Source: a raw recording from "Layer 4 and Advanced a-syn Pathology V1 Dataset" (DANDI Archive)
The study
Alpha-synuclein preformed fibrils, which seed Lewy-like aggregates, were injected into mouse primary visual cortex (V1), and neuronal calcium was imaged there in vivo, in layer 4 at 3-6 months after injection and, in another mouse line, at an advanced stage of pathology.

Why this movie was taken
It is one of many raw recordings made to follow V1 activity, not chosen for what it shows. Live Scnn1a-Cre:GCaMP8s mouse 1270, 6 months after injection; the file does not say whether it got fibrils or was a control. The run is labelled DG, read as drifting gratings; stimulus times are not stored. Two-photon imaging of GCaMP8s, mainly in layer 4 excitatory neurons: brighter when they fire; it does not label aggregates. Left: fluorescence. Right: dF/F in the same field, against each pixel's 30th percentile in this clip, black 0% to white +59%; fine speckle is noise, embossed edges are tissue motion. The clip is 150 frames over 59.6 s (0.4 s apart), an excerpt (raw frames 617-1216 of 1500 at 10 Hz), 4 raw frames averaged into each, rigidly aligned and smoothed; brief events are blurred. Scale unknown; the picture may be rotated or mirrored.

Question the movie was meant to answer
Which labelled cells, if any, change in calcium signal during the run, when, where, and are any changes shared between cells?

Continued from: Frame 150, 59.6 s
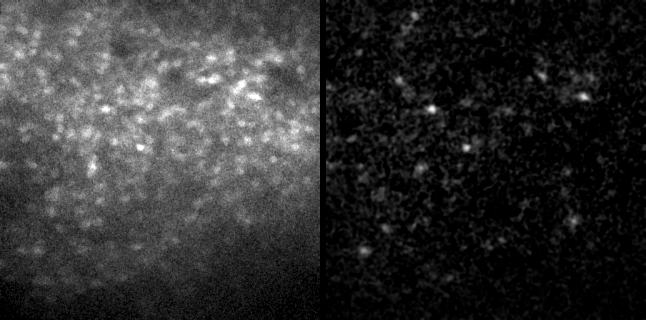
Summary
Layer 4 excitatory neurons relay thalamic visual input within V1. Their spikes admit calcium and brighten GCaMP8s, and the signal fades as calcium is cleared. Throughout the clip, a small, scattered and changing set of neurons was active while most labelled cells stayed near baseline. Early on, two adjacent neurons took opposite courses (3.6–4.8 s), then faded together by 7.2 s; the same pair swapped again near 46.4 s. Some neurons stayed active for seconds, probably by repeated spiking: one from 16.8 to about 22 s, another beside a vessel shadow from 37.6 to about 43 s. Others faded within about a second. Several separated cells brightened almost together at 37.6–38.0, 46.0 and 50.0–50.4 s, then faded out of step. Beneath this, a diffuse signal rose and fell by 10–20% across the field. About 30% of its variance follows a 4.0 s cycle, with lows near 4, 8, 12 s and so on to the end; the rest is irregular. Somata follow the cycle too: few begin to brighten in its falling phase. The clip ended with another handoff at 59.2–59.6 s.

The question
The movie answers this partly. Scattered somata change in the dense band, at its margins and in the dim region. Neurons that stay bright or rise while the field darkens are the best evidence of individual firing (19.6, 44.0, 53.6 and 59.6 s). Some changes are shared: three separated neurons were bright together at 38.0 s, but their different offsets show that they were not one common signal. The diffuse signal is shared and partly paced at 4 s. The same period appears in grating runs from two other mice and more weakly in this mouse's second grating run, but not in spontaneous runs from this mouse or another, so repeated gratings probably drive it. The changes scale with tissue brightness, which rules out screen light or a detector offset. Vessel shadows change almost as much as tissue, so some of it is out-of-focus signal or brightness change. Spontaneous runs also show large field-wide drops, so any single drop may have another cause. Without stimulus times, tuning cannot be assigned; without treatment, neither can a fibril effect. Silence in the dim region is weak evidence.

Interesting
1. Gratings seem to pace the diffuse signal more clearly than any one cell. In layer 2/3 of mouse V1, neuropil responds to gratings more reliably than single somata and is coherent over at least 200 µm (PMC5519560). I am fairly sure of the 4 s period, moderately sure it is visual, and unsure how much is neuropil. The signal is sometimes regional (28.4, 51.2, 56.8 s), which could be local neuropil activity or focus tilt. Stimulus-aligned averages, with a calcium-insensitive second fluorophore, would test it.

2. Some neurons seem to be reused. A cell beside a vessel shadow is active at 0.0 and 38.0 s; one band neuron at 38.0, 53.6 and 59.6 s; another at 0.0, 53.6 and 59.6 s. This could reflect repeated preferred stimuli or high excitability. I am fairly sure of the recurrence, not its cause. Stimulus-aligned traces and spontaneous recordings of the same cells would test it.

3. Neurons recruited together stop at different times (38.0 to about 43 s), and some stay active longer than one 4 s cycle, so a single stimulus does not simply switch them on and off. Common input may start them, while tuning, adaptation or inhibition sets duration. Confidence is moderate for the timing, low for the mechanism. Repeated identical gratings, followed by manipulating inhibition, would test it.

